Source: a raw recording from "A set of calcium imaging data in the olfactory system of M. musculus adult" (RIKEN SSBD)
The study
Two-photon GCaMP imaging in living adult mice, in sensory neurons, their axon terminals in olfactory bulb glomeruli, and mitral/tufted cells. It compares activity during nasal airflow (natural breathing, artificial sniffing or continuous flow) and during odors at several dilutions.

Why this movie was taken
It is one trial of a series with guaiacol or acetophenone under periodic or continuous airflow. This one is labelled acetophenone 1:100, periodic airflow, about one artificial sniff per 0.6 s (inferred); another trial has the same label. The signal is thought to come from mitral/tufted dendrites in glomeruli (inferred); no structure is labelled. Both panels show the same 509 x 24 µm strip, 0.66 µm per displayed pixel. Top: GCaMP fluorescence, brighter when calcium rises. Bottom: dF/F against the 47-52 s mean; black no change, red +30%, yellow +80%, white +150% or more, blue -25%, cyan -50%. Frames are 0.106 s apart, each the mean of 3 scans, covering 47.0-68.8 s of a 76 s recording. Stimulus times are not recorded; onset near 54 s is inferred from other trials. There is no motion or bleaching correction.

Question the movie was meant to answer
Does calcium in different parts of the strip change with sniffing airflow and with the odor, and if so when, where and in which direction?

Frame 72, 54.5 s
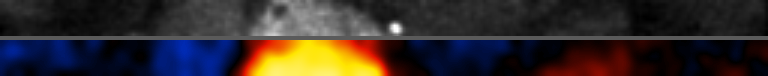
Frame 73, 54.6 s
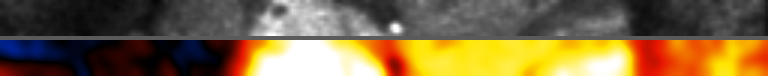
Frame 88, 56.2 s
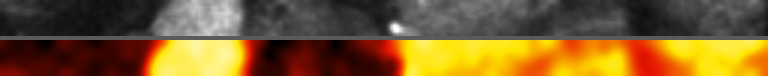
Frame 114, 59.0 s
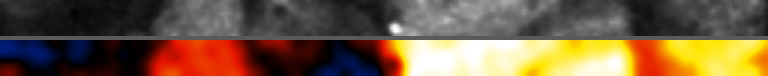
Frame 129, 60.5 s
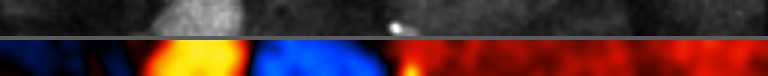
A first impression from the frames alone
The first odor responder loses its odor response sniff by sniff, then stays unresponsive to airflow. Seen: this territory leads at 54.5 s, its peaks shrink from over +140% to about +5% by 60.0 s while adjacent territories keep pulsing, and it then stays near -25 to -30% to the end with almost no sniff modulation. The near end and first territory show that airflow continues. Inference: the most sensitive glomerulus may be shut down by its own strong input through receptor adaptation, presynaptic GABA-B/D2 inhibition or a lasting change in the tufts. It would then be blind to airflow as well as odor. Depolarization block during odor fits poorly, because small early bursts persist. The notes report that it also fell below its mean under continuous airflow and recovered there, so pulsed airflow may prolong the silence.

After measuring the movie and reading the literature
Odor-driven territory stops following sniffs afterwards
In a mouse smell centre, the patch that answered acetophenone first weakened with each odor pulse and then sat below its resting level without following the pulsed air until the movie ended about eight seconds later, in 2 of 2 pulsed-air trials, whereas its resting level came back in 2 of 2 steady-air trials.

The cause cannot be tested here: there is no recording of sensory terminals or glutamate, no odor or flow trace, and nothing after 68.8 s. Seen is the following.

Territory B, beside the bright territory, answers acetophenone one frame before any other in 4 of 4 acetophenone movies. In the main movie its peaks shrink pulse by pulse from +286% to +8%, while its right-hand neighbour loses about a quarter. The last odor pulses are still followed, with a swing no bigger than clean air gave before. When odor ends, calcium drops to about half of baseline and the sniff rhythm becomes indistinguishable from other frequencies over 62-68.8 s, in 2 of 2 pulsed acetophenone trials. The same measure still finds the rhythm in the near end, A and C, so air is moving. Position, texture, full spatial extent and the small loss from averaging three scans argue against an artefact. The observation is confirmed, with a qualification: D loses its rhythm in one of the two trials and most of it in the other, and C is reduced.

In 2 of 2 continuous-flow trials B falls to the same level but half-recovers near 66 s; in 0 of 2 pulsed trials does it do so by the end. After guaiacol under pulsed air, B's smaller, slow response is also followed by loss of most of its rhythm.

The best explanation, inferred, is adaptation of the sensory neurons feeding B. Basal glomerular activity rests on spontaneous and airflow-driven sensory firing, and M/T suppression usually accompanies reduced glutamate; losing resting calcium and airflow rhythm together fits reduced drive. Adaptation inside the bulb is documented and remains open.

The first reader's idea that strong input shuts the glomerulus down is only partly supported. The near end under guaiacol responds as strongly and keeps its rhythm, and B loses most of its rhythm after a weaker guaiacol response. Across modes the longer silence followed the smaller summed B response (35-42 versus 76-79). A higher effective dose in pulsed trials is suggested by A, C and E, but B's own peak is equal and guaiacol shows little such difference. Dose, washout and pulsing are therefore unresolved, on two trials against two, apparently from one animal.

Reduced M/T glomerular responses for minutes after a long odor are known, as is adapting glutamate input. What I did not find is lost clean-air following in one glomerulus with mode-dependent recovery. The probable source paper could not be opened, so its treatment is unknown.

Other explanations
1. Adaptation or inhibition within the bulb (presynaptic GABA-B/D2, feed-forward, tuft change), about 25%. For: M/T adaptation beyond input is reported (PMC8474650). Against: must remove tonic drive for 8 s after odor; B's integrated response was smaller in pulsed trials (34.8-41.9) than continuous (76.1-79.3), yet silence lasted longer.
2. Residual odor keeping a sensitive receptor adapted, cleared more slowly by pulsed air: about 35% as a contributor, overlapping the main explanation. Untestable without flow and odor traces.
3. Pulsing itself prolongs silence: about 15% as a contributor; 2 versus 2 trials, confounded with dose, washout and trial order.
4. Lateral inhibition from C, D, E, about 5%. Against: they are back at or below baseline by 62-64 s. It could outlast them.
5. Depolarization block, about 5%. Against: calcium is low and late odor pulses are still followed.
6. Focus, drift, bleaching, averaging or display artefact, under 3%. Averaging 3 scans (0.106 s) leaves 95% of a 1.68 Hz rhythm and 80% of its second harmonic, and the same averaging shows rhythm in N, A and C. The excerpt ends at 68.8 s, so it bounds the silence from below only. A one-plane strip may miss deeper tufts of B. The 'below baseline' size depends on a baseline raised by pulsed air and on the unknown offset; absolute levels (7.3 versus 12.3-13.1 units at the end) still separate the modes.

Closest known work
Nearest opened: PMC8059884. M/T glomeruli at 2 Hz inhalation; glutamate input adapts more at high concentration, and suppressed M/T calcium goes with suppressed glutamate. Left as new: loss of clean-air following after odor in one glomerulus, and its different recovery under two flow modes (passages read do not cover these).
PMC4585128 (opened): after 30 s odor, M/T GCaMP2 glomerular responses are reduced for minutes, attributed to peripheral input. Same direction; tested with odor, not clean air.
PMC8474650 (opened): M/T adapt more than sensory input; recovery time left to future work.
PMC13116878 (opened): basal glomerular activity depends on spontaneous and airflow-driven sensory firing; no odor-induced silence in passages read.
PMC11908152 (opened): more sensitive M/T glomeruli are more non-monotonic with concentration; stated not to be rapid adaptation.
PMC5890244 (opened): acetophenone activates receptor M72; earlier M/T responses for higher-affinity ligands; first sniff only.
PMC4672005 (opened): M/T odor responses change after the first sniff as if concentration were lower.
PMC7335155, PMC8127944, PMC7378796 (opened): nothing matching in passages read.
PMC6666444, Lecoq 2009 (attempted, not open; known only from citing text): peripheral adaptation codes for high concentration. PMC11753175 (attempted, not open). Inagaki 2020, Verhagen 2007: not opened.

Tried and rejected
Rejected: focus or lateral shift, bleaching, clipping, part-field change, temporal averaging. Rejected: only B loses sniff rhythm (D also does in 123; C is reduced). Rejected as sufficient: a large response silences a glomerulus (N under guaiacol does not fall silent). Not supported: silence scales with B's own summed response across modes. Weakened: dose as the whole cause of the mode difference (B's peak equal). Not testable: loss of sniff rhythm in continuous flow, where none exists before odor; odor answer during silence; recovery time in pulsed flow. All 10 searches used; source paper not found.

